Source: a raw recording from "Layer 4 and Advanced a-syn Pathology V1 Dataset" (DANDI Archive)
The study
Alpha-synuclein preformed fibrils, which seed Lewy-like aggregates, were injected into mouse primary visual cortex (V1), and neuronal calcium was imaged there in vivo, in layer 4 at 3-6 months after injection and in another mouse line at 11-13 months.

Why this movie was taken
It is one of many runs collected to follow neuronal activity after injection. It is a spontaneous activity run in live Scnn1a-Cre:GCaMP8s mouse 1269, 3 months after injection; the file does not say whether this mouse got fibrils or was a control. Two-photon imaging shows GCaMP8s, a calcium indicator targeted mainly to layer 4 excitatory neurons; it brightens when they fire and does not label aggregates. Left: fluorescence, fixed contrast. Right: same field as dF/F against each pixel's 30th percentile in the clip, black 0% to white +87%; fine speckle is noise and embossed edges are tissue motion. The clip is a 59.6 s excerpt (raw frames 303-902 of 3000, recorded at 10 Hz), with 4 raw frames averaged per movie frame (0.4 s each), rigidly aligned, downsized and smoothed; bleaching is uncorrected. Brief events are blurred by the averaging. Depth and spatial scale are not recorded; the picture may be rotated or mirrored.

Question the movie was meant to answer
Which cells, if any, change in calcium during a spontaneous run, when, and how are any changes distributed in space and time?

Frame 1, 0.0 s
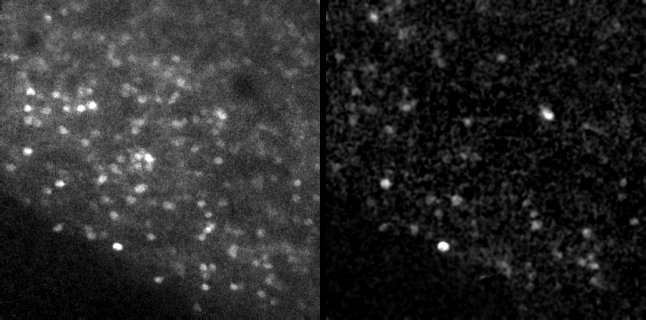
These are mainly layer 4 excitatory neurons of mouse V1, the cells that in the healthy cortex receive visual thalamic input, excite one another locally and pass activity to superficial layers, while inhibitory interneurons, probably unlabelled here, restrain them. When such a neuron spikes, voltage-gated channels admit calcium, GCaMP8s binds it and brightens, and the signal fades as calcium is pumped out and buffered. A transient therefore reports recent firing, not individual spikes. The run probes how this circuit fires without a programmed stimulus; whether fibril-seeded pathology is present is unknown.

At this moment activity is sparse. Among many visible somata, only a few stand well above their own baseline: one beside the dark, signal-poor margin, one far across the field near a round dark gap that is probably a blood vessel, and a third, weaker one. Scattered others are faintly raised, so firing is neither synchronous nor confined to one patch. Several of the brightest somata in raw fluorescence show little dF/F, which suggests high indicator expression or steadily raised calcium rather than a fresh transient. One frame cannot show whether the active cells are rising or already decaying.

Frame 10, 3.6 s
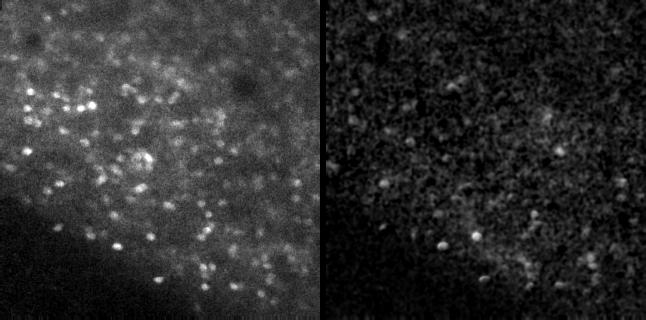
The layer 4 neurons are taking turns firing rather than firing as a group. The cell beside the dark margin and the one near the probable vessel were already at or past their peaks when the excerpt began. The vessel-side cell loses a little over half its signal by 3.2 s and stays visibly raised, while the margin cell loses only about a quarter by then and halves at 3.6 s. GCaMP8s usually decays from a single spike in well under a second (PMC10060165 for its fast kinetics), so such slow declines probably reflect bursts or continued spiking while calcium is cleared, ending later in the margin cell.

The third, weaker cell brightens again by 1.6 s and then falls by 3.2 s, which suggests renewed firing. Near it, another soma jumps at 1.6 s and is almost gone by 3.2 s, a brief transient. By 3.6 s two more somata have switched on, one near the margin cell and one near the vessel-side cell. With so few events, these pairings could be chance. No wave crosses the field; the faint haze near the margin at 3.6 s could be neuropil activity or motion.

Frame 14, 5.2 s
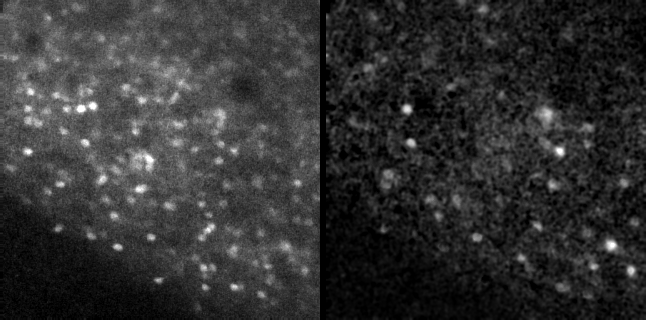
The layer 4 population is becoming more active, but its neurons still switch on at different times and in scattered places. The soma that had just come on near the vessel-side cell peaks at 4.0 s, dips and stays raised to 5.2 s, which suggests repeated spiking. Across the field, a neuron jumps at 4.4 s and holds. It is among the brightest in raw fluorescence, so strong resting signal does not mean a silent or calcium-saturated cell. A neighbour brightens clearly at 5.2 s. Of two neurons beyond the far end of the margin, one climbs from 4.4 s and is strong by 4.8 s, while the other becomes clear only at 5.2 s. Meanwhile the recently active soma by the margin drops quickly at 4.0 s, then lingers at a low level, and the vessel-side cell itself rises again within a broader patch, perhaps with neighbouring cells or out-of-focus neuropil.

These overlapping but staggered onsets could reflect a shared rise in thalamic or arousal-related drive, or chance. At 5.2 s the diffuse signal also steps up by roughly 7–10% across the whole field, without visible displacement. Neuropil calcium is known to be coherent over at least 200 µm in superficial mouse V1 (PMC5519560), so a shared input is plausible, though a change in focus or illumination could contribute.

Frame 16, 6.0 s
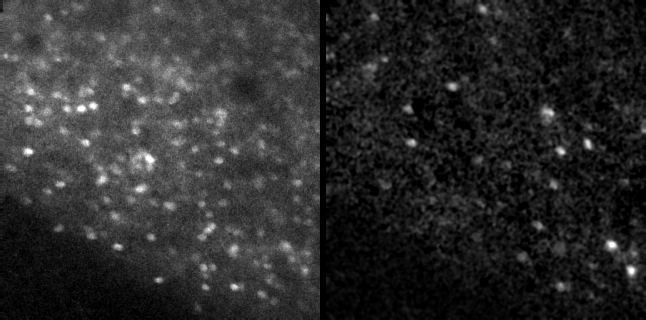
The layer 4 neurons keep handing activity from cell to cell: some settle while others switch on, so the rise seen at 5.2 s does not build into a population burst. Near the vessel-side cell, one soma jumps from weakly raised at 5.2 s to its peak at 5.6 s and is already easing at 6.0 s. A second, well away from it, jumps at 5.6 s and holds, which suggests spiking that balances calcium clearance. The two neurons beyond the far end of the margin stay strongly raised, probably through continued firing. The strongly fluorescent neuron across the field holds to 5.6 s, then loses about a third of its signal; a dark patch beside it suggests slight motion may exaggerate the drop. Its neighbour peaks around 5.6 s, while a soma along the margin fades to near baseline.

The broad patch at the vessel-side cell contracts to a compact spot, favouring at least one active soma within surrounding neuropil or out-of-focus signal. The field-wide diffuse signal subsides too, without spreading and without recruiting most somata, so any shared drive behind it was brief or too weak to make most cells fire.

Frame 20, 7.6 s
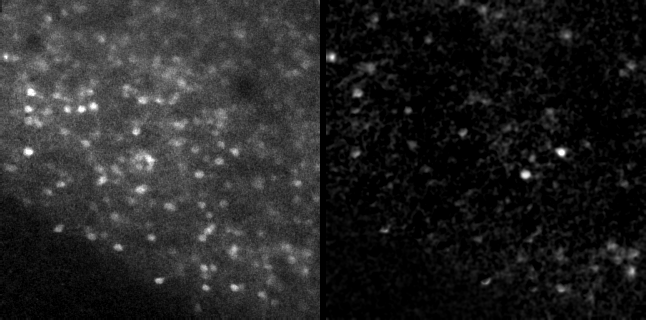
The layer 4 population keeps its turnover: most neurons active at 6.0 s have quieted by 7.6 s, while a few elsewhere take over. Decay times differ widely. One soma in mid-field, and one near the vessel-side cell, dim from 6.4 s and lose most of their signal by about 7.2 s, as expected when firing stops and GCaMP8s releases calcium. The two neurons beyond the far end of the margin decline unevenly: one falls to under half its peak by 7.6 s, while the other drops at 6.4 s, rebounds at 6.8 s and is still well raised, so it is probably still spiking. The broad patch at the vessel-side cell also fades.

One soma near the vessel-side cell instead stays strongly active throughout and is brighter from 6.8 s, which suggests sustained firing. Close to it, another is faintly raised at 7.2 s and jumps at 7.6 s; local coupling is possible, but one pairing could be chance. Far across the field, an edge cell rises from 6.4 s, peaks at 6.8 s and then falls, though motion at the border makes its amplitude uncertain. The diffuse background dims across the field at 7.6 s, perhaps from quieter neuropil or a slight focus change.

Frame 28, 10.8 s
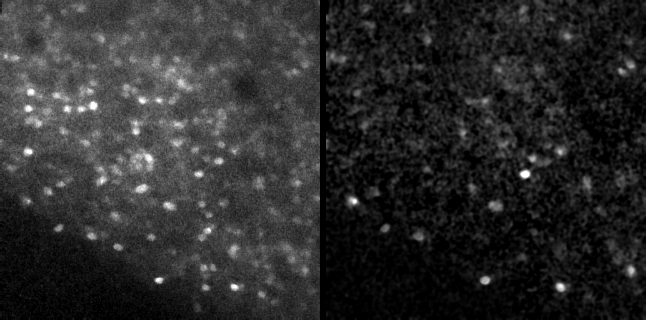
Layer 4 activity shifts toward the margin, where several neurons switch on within about 2 s, a looser grouping than the earlier scattered handoffs. Two margin somata climb by 8.8 s; one stays strongly raised to 10.8 s, the other weakens after 9.2 s. A third appears at 9.2 s, dips by 10.4 s and surges at 10.8 s, suggesting renewed firing. Another grows from 9.6 s, and a cell beyond the far end stays raised. The staggered onsets argue against one synchronous burst; shared drive is possible, but a slight focus shift at this edge could add to the cluster.

Of the two strongly active neighbours at 7.6 s, one declines slowly, keeping roughly 60% of its signal at 8.8 s and about half by 10.8 s. The other holds to 8.4 s, then nearly doubles by 9.6 s and stays there, the strongest response in the field. A single GCaMP8s transient would have decayed, so it is probably spiking at a raised rate while its neighbour slows, and the two are not firing in lockstep.

Diffuse signal builds gradually across the field from 8.8 s, perhaps from neuropil activity or a focus change, while most somata stay near baseline.

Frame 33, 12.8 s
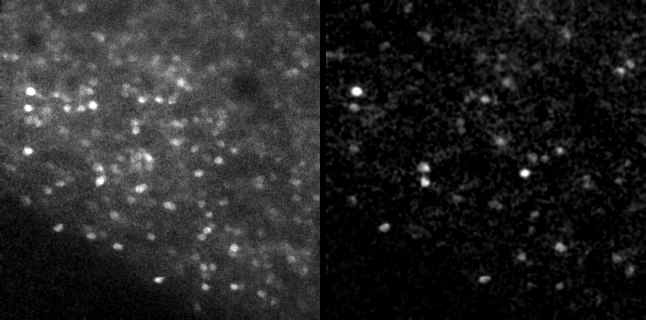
Layer 4 activity moves from the margin into the tissue interior, with the tightest shared onset so far. At 11.2 s, at least five somata in three separate groups brighten together: a pair far from the vessel, a pair in mid-field and two cells between them and the vessel. The diffuse signal is still raised then, but it is gone by 11.6 s while these somata persist, so the haze alone cannot explain them. A brief common input, seen partly as neuropil calcium, could have recruited them; motion could still contribute to the haze.

Their courses then diverge. One cell of the far pair climbs to 12.8 s, while its partner stays weak. In the mid-field pair, the upper cell leads and the lower becomes strong only at 12.8 s, so each neuron probably fires its own spike train.

Most of the margin group quiets, although one margin soma recovers from 12.0 s. The neuron that had rebounded earlier remains strongly active, consistent with continued spiking.

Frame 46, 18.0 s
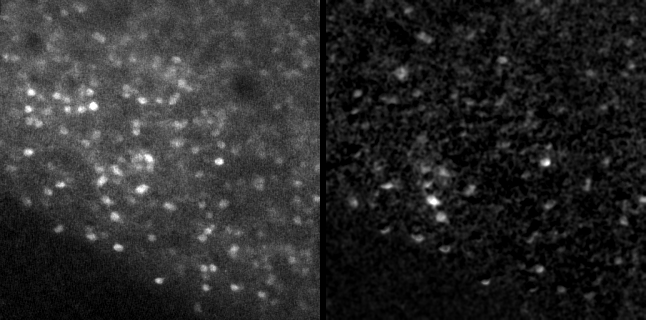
The sustained firers of the last several seconds now stop, and different layer 4 neurons between mid-field and the margin take over. The mid-field pair is strong from 13.6 s, but the upper cell leads at first, the lower at 15.2 s and the upper again at 16.4 s before both fade, supporting separate spike trains under perhaps shared drive. The leading cell of the far pair and the long-active rebounding neuron outlast that peak, then decline by 17.2 s, probably as spiking stops and calcium is cleared.

A margin neuron switches on at 14.4 s and declines slowly. At 16.4 s, two adjacent somata between the mid-field pair and the margin rise together; one dips, then surges at 18.0 s. A neuron near the formerly long-active cell also strengthens by 18.0 s. Local recruitment or shared input could explain such neighbouring activity. Flattened, edge-like signals across the field at 18.0 s indicate motion, so those final amplitudes are uncertain and the weak margin signals may not be firing.

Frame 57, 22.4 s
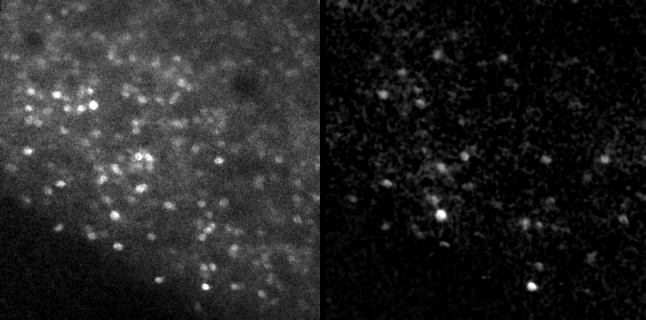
Layer 4 neurons again fire in separate bouts, and two clearly restart after quieter spells. Once the 18.0 s motion clears, the two adjacent somata between mid-field and the margin remain bright at 18.8 s, so their firing was real. The upper is already fading as the lower surges to its peak at 18.4 s. The lower falls near baseline by 20.8 s, then climbs again from 22.0 s and is strong at 22.4 s with the upper only faintly raised. That second bout suggests the lower cell does not need strong firing from its neighbour; each probably integrates partly shared input. Far from both, a neuron on the vessel side near the far edge jumps at 18.4 s to one of the strongest signals in the field, and then declines over about 3 s.

The margin neuron that surged at 10.8 s and fired again at 14.4 s starts another bout at 20.0 s, peaks around 20.8 s and is almost quiet by 22.4 s. In contrast, one beyond the margin's far end rises by 18.8 s and is strongest at 22.0–22.4 s, probably through repeated spiking. Two mid-field neighbours also trade strength, weakly. Diffuse signal rises at 19.6–20.0 s and later subsides without a population burst; neuropil activity or a focus change could explain it.

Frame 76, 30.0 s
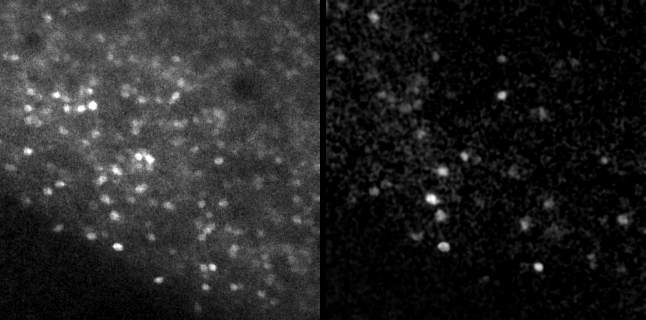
Layer 4 neurons near the margin fire together, fall quiet and then largely re-engage, the clearest recurring group so far. At 22.8–23.2 s the upper cell of the adjacent pair joins the already active lower one, and two neurons toward the margin brighten with them. All four weaken by 26.4 s and the group is near baseline at 28.8 s. At 30.0 s the pair and one margin neuron are active again, now with the upper cell leading; the fourth stays quiet. This strengthens the case for shared input or local excitation, with each cell still responding differently, though two episodes could be chance.

Activity is low across the field at 26.4 s. Diffuse signal also dims, so a lull in common drive is possible, but a slight focus change could contribute. Beyond the margin's far end, the sustained firer fades as its neighbour takes over, strong from 27.2 to 30.0 s and so probably spiking repeatedly. The margin neuron that fired at 20.8 s restarts alone at 27.2 s, reaches its largest response so far at 28.0 s, about 150% above baseline, and drops by more than two-thirds within 0.8 s. Such a fast decline fits a short burst that stops abruptly.

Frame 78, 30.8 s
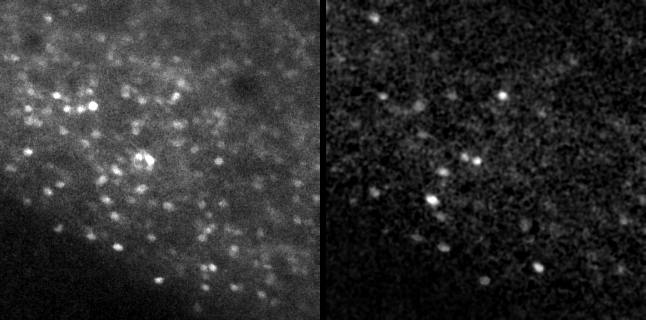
Firing within layer 4 shifts inward from the margin group to two close neighbours in mid-field, while the margin group splits apart again. The mid-field neighbours lie in one of the brightest patches in raw fluorescence and join one after the other. One is already active at 30.0 s and changes little, while the one farther from the margin jumps from barely raised at 30.4 s and stays strong at 30.8 s. Local excitation could produce that order, as could shared input reaching cells with different thresholds.

In the adjacent pair nearer the margin, the upper cell stays strong, probably through continued firing, as the lower one fades. The margin neuron below them holds to 30.4 s and then drops, so this second group episode is breaking up cell by cell. A neuron on the vessel side of mid-field also dips slightly and strengthens, and the sustained firer beyond the margin's far end remains active.

Weaker somata across the far interior fade against a diffuse rise at 30.8 s that spans the field. Neuropil activity or a focus change could produce that rise, but it is not population firing.

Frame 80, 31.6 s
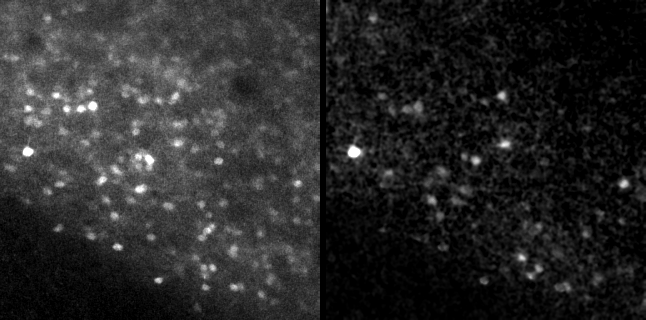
Layer 4 activity breaks away from the margin and mid-field groups and restarts in widely separated neurons. The strongest newcomer lies near the margin's near end, opposite the sustained firer. It jumps at 31.2 s and climbs further by 31.6 s, with its raw fluorescence rising too, so it is probably firing a burst that loads calcium faster than it is cleared. A neuron across the field, near the far edge, appears at its brightest at 31.2 s and settles to about two-thirds of that by 31.6 s. A third, between mid-field and the vessel, is already rising at 31.2 s and is strong by 31.6 s. Three near-simultaneous onsets this far apart do not look like local spread; shared input or chance fits better.

The upper cell of the adjacent pair steps down through both frames, ending that group's second episode. The mid-field neighbours and vessel-side neuron also weaken by 31.6 s, and the sustained firer fades as two nearby somata brighten modestly. Crescent-shaped signals at 31.2 s indicate motion, so weaker changes are uncertain. Diffuse signal drops on the vessel side by 31.6 s while these somata stay active.

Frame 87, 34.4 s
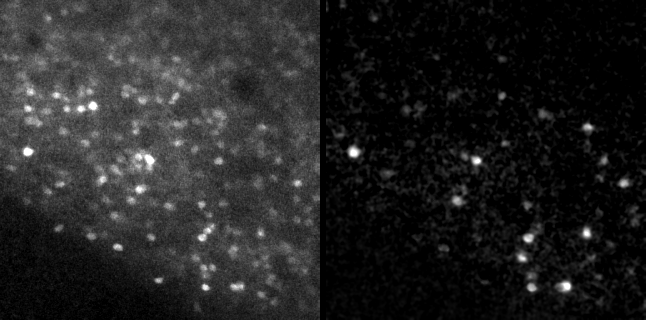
Layer 4 firing regroups beyond the margin's far end and in the interior beside it, with one of the stronger shared rises so far. Recruitment is staggered: one soma there climbs from 32.0 s and a second, further inside, is also raised. Another is on by 33.6 s, and at 34.0 s several brighten together. One of these was active at 31.6 s and had gone quiet, so it has fired again. A neuron farther toward the interior also jumps at 34.0 s. This spread fits a brief shared input reaching cells already near threshold, perhaps reinforced by local excitation. The somata stay compact, brighten in raw fluorescence and persist at 34.4 s as diffuse signal falls, so neuropil or focus alone is unlikely.

The newcomer near the margin's near end stays strong but eases after 32.8 s, probably from sustained spiking that is now slowing. The vessel-side neurons fade, while one mid-field neighbour fades by 32.8 s and jumps again at 34.4 s, later than the group.

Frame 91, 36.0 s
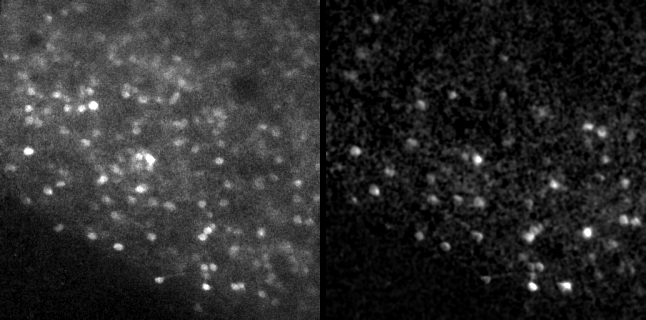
The regional burst beyond the margin's far end breaks up cell by cell, while layer 4 firing becomes more scattered. One member of that group is nearly quiet by 35.2 s, as expected when spiking stops, while its close neighbour peaks at 34.8 s and then declines more slowly. The neuron farther inside dips at 34.8 s but climbs to its brightest at 36.0 s. Of the cells nearest the far end, one stays strong throughout, while another sags by 34.8–35.2 s and then doubles at 35.6 s, so it has fired a second burst. The mid-field neighbour that jumped at 34.4 s similarly slips by 35.2 s and recovers at 35.6 s, while the newcomer near the margin's near end keeps easing. A neuron not far from it switches on at 35.2 s.

By 36.0 s many somata are modestly raised across the field, including two adjacent cells near the far edge, on from 35.6 s, and one inside them. Shared drive is possible, but crescent-shaped signals and a thin process emerging beside a margin soma suggest motion or a focus shift, so this apparent wider recruitment is uncertain.

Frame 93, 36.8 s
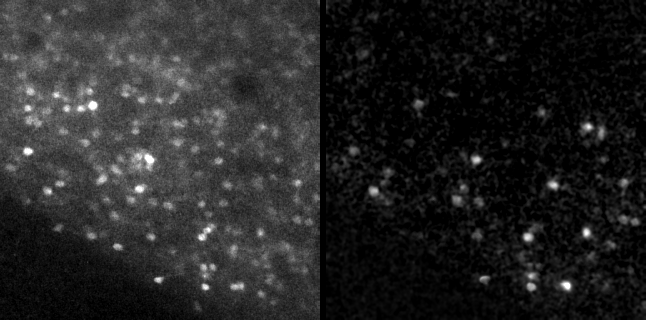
Layer 4 activity narrows from the modest, widespread rise at 36.0 s to a smaller set of strongly active neurons. Many weakly raised somata fade by 36.8 s as diffuse signal falls and the thin process beside the margin soma disappears from view. This supports motion or a focus shift as a contributor to that apparent recruitment, although a brief shared input that ended would look similar.

The brightest cells persist: the neuron inside the far-end group eases only slightly, one neuron beyond the margin's far end stays strong, and another between mid-field and the far edge holds, probably through continued spiking. Around them, cells again diverge. In a tight cluster inward from the far end, one soma dips at 36.4 s and rebounds by 36.8 s while its partner fades, suggesting renewed firing. Closer to the far end, a soma switches on at 36.8 s just beside one that has weakened. A third, below mid-field, also strengthens at 36.8 s, so recruitment continues locally without a population burst.

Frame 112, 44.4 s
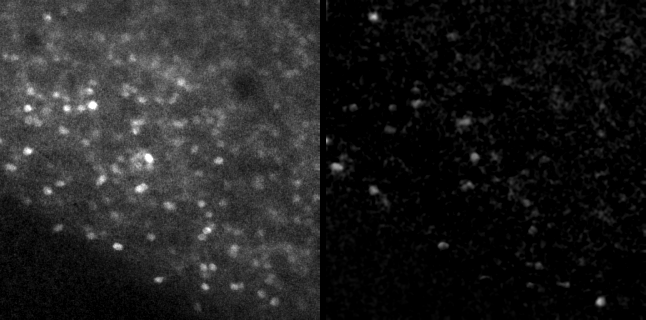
The regional firing beyond the margin's far end dies out cell by cell, leaving layer 4 activity sparse and mostly elsewhere. One of its members beyond the margin's end is weak by 39.2 s. The neuron farther inside dips by 38.0 s, surges again at 38.4–38.8 s, then declines and is faint by 41.6 s, probably because continued spiking slowed and stopped.

Other neurons follow their own courses. At the margin's near end a soma barely raised before jumps at 37.2 s, peaks at 38.0 s and settles lower. Not far from it, another fades, fires a short bout at 38.4–38.8 s and a second by 40.8 s, then falls. A mid-field soma peaks at 39.2 s and declines over several seconds, too slowly for a single brief transient. A neuron in the corner opposite the far end is on from 38.4 s, weakens, then recovers by 43.2 s. Several of these distant rises fall near 38.4 s, which fits shared input or chance better than local spread.

Activity is lowest around 42 s. Beyond the far end a soma then brightens from 42.4 s and stays on to 44.4 s, so that region can still be recruited. Diffuse signal falls after 40.8 s across the field and even over the margin, so less common drive, a focus shift or dimmer illumination could all deepen this lull.

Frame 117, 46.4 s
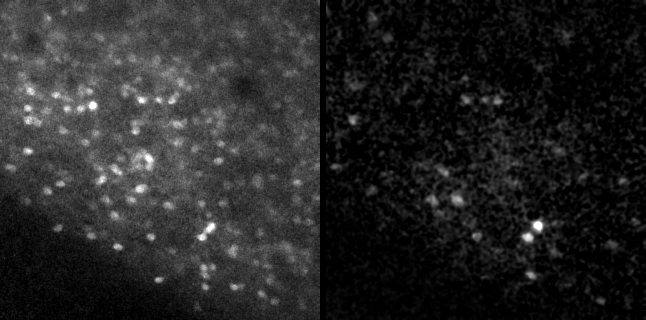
Layer 4 activity rebounds from the lull, with neurons again joining one after another. At 45.2 s several somata along and just inside the margin brighten within a band of diffuse signal. The band mostly clears by 45.6 s, so brief neuropil activity or a focus shift is possible, but one compact soma inward from the margin's far end peaks then and stays strong, supporting real firing. Its touching neighbour remains only faintly raised until it jumps at 46.4 s, about 1 s later, as the first eases. Local excitation could produce that order, as could shared input reaching cells with different thresholds.

Toward the vessel, one soma flashes at 45.6 s and decays as two neighbours in its row rise modestly at 46.0 s. A looser group between mid-field and the margin also strengthens then. Meanwhile the far-end soma still active at 44.4 s and the opposite-corner neuron fade, probably as spiking stops. Interior haze at 46.4 s remains ambiguous between neuropil and focus.

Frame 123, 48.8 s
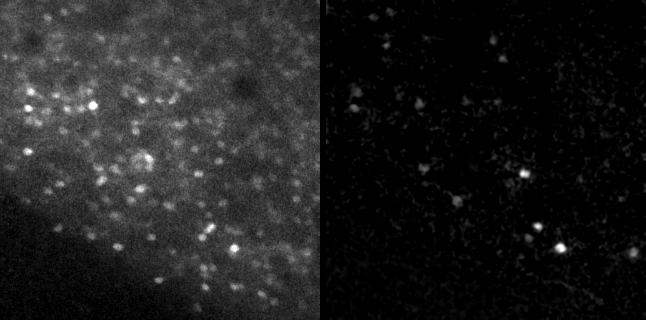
Layer 4 firing moves on from the touching pair, inward from the margin's far end, to separate neurons around it. The brighter member of the pair stays strong from 46.4 to 48.4 s and eases only at 48.8 s, probably through repeated spiking. The other holds to 47.2 s, halves at 47.6 s, recovers slightly at 48.0 s and is faint by 48.8 s, so the two again follow separate spike trains.

A nearby soma farther along is only a diffuse patch at 48.0 s, compact at 48.4 s and among the strongest in the field at 48.8 s. Another, deeper in the interior, jumps within that last step. It is the neuron that fired for several seconds from 7.6 s and had been near baseline since about 20 s, so it can rejoin after a long silence. Both brighten in raw fluorescence while the diffuse signal drops, which supports real bursts. Local excitation or shared input could recruit them.

One looser-group neuron dips, peaks at 48.0 s and fades, while the row toward the vessel quiets after 48.0 s. A thin process appears beyond the far end at 48.8 s; neurite calcium is possible, but the broad dimming also suggests a focus shift.

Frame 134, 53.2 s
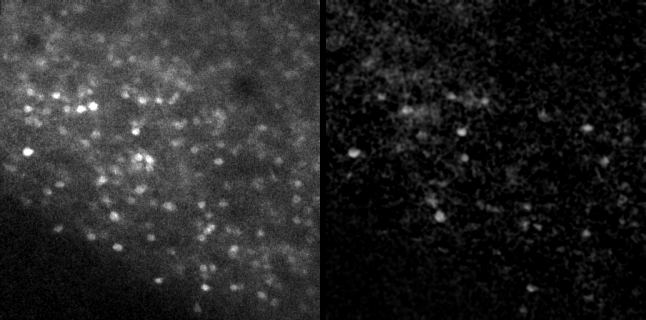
Many of the layer 4 neurons active at 48.8 s wind down, and firing passes to cells far apart. By 49.6 s the soma inward from the margin's far end has lost about half its signal, as expected when a burst ends. The deeper interior neuron peaks at 49.2 s and fades by 50.4 s. The long-active member of the touching pair dips at 49.6 s, then fires again and stays up to 51.6 s. Meanwhile a mid-field soma, one in the row toward the vessel and one at the field edge beyond the far end have switched on by 49.6 s. Shared input or chance fits this wide spacing better than local spread.

Their courses diverge: the row soma drops to just over half its peak and holds, while the mid-field soma declines slowly to 53.2 s, both probably through continued, slower spiking. The edge neuron has mostly faded by 51.6 s, when a nearby one is bright. The neuron near the margin's near end that burst at 31.2 s starts again at 50.4 s, peaks around 51.6 s and remains raised.

A brief dimming at 52.4 s spans the whole field, margin included, so it looks more like focus or illumination than silence. By 53.2 s a soma inside the margin and one below the vessel have strengthened. Broad haze away from the vessel also rises, with a compact soma within it; neuropil activity or a focus shift is possible.

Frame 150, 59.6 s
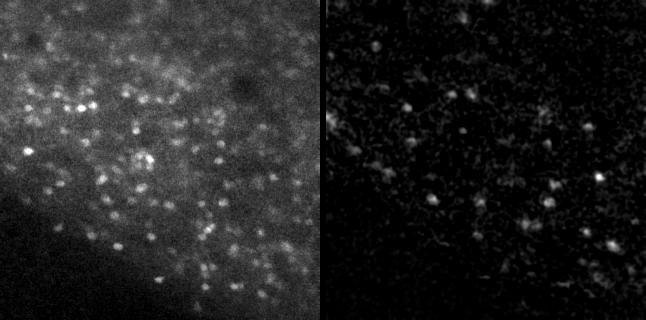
Layer 4 firing shifts from scattered neurons near the margin and in mid-field to a loose group in the interior beneath the vessel. The haze clears by 54.4 s, but its compact soma stays active to 59.6 s, favouring real, repeated spiking. The near-end margin neuron is strong at 54.4 s, partly recovers at 57.6 s and then fades. The long-active mid-field soma becomes weak only at 59.6 s, while a touching neighbour builds to a peak at 55.6 s and decays within 2 s. Just beyond them another soma jumps at 55.6 s, the strongest in the field then, and eases by 56.8 s.

Diffuse signal rises at 56.4 s. One soma inward from the margin's far end starts then, peaks sharply at 56.8 s and decays, and several interior somata brighten at 57.6–58.0 s. Shared drive is possible, though motion may contribute. Two keep climbing as the haze subsides, one becoming the strongest in the field by 59.2–59.6 s, so calcium entry outpaces clearance. Others nearby come and go.

Across this excerpt, activity is mostly sparse and staggered, with brief regional groupings but no clear population-wide burst or travelling wave: of about 100 responsive somata, fewer than one in five is clearly raised at any moment. This clip alone cannot link that pattern to fibrils.

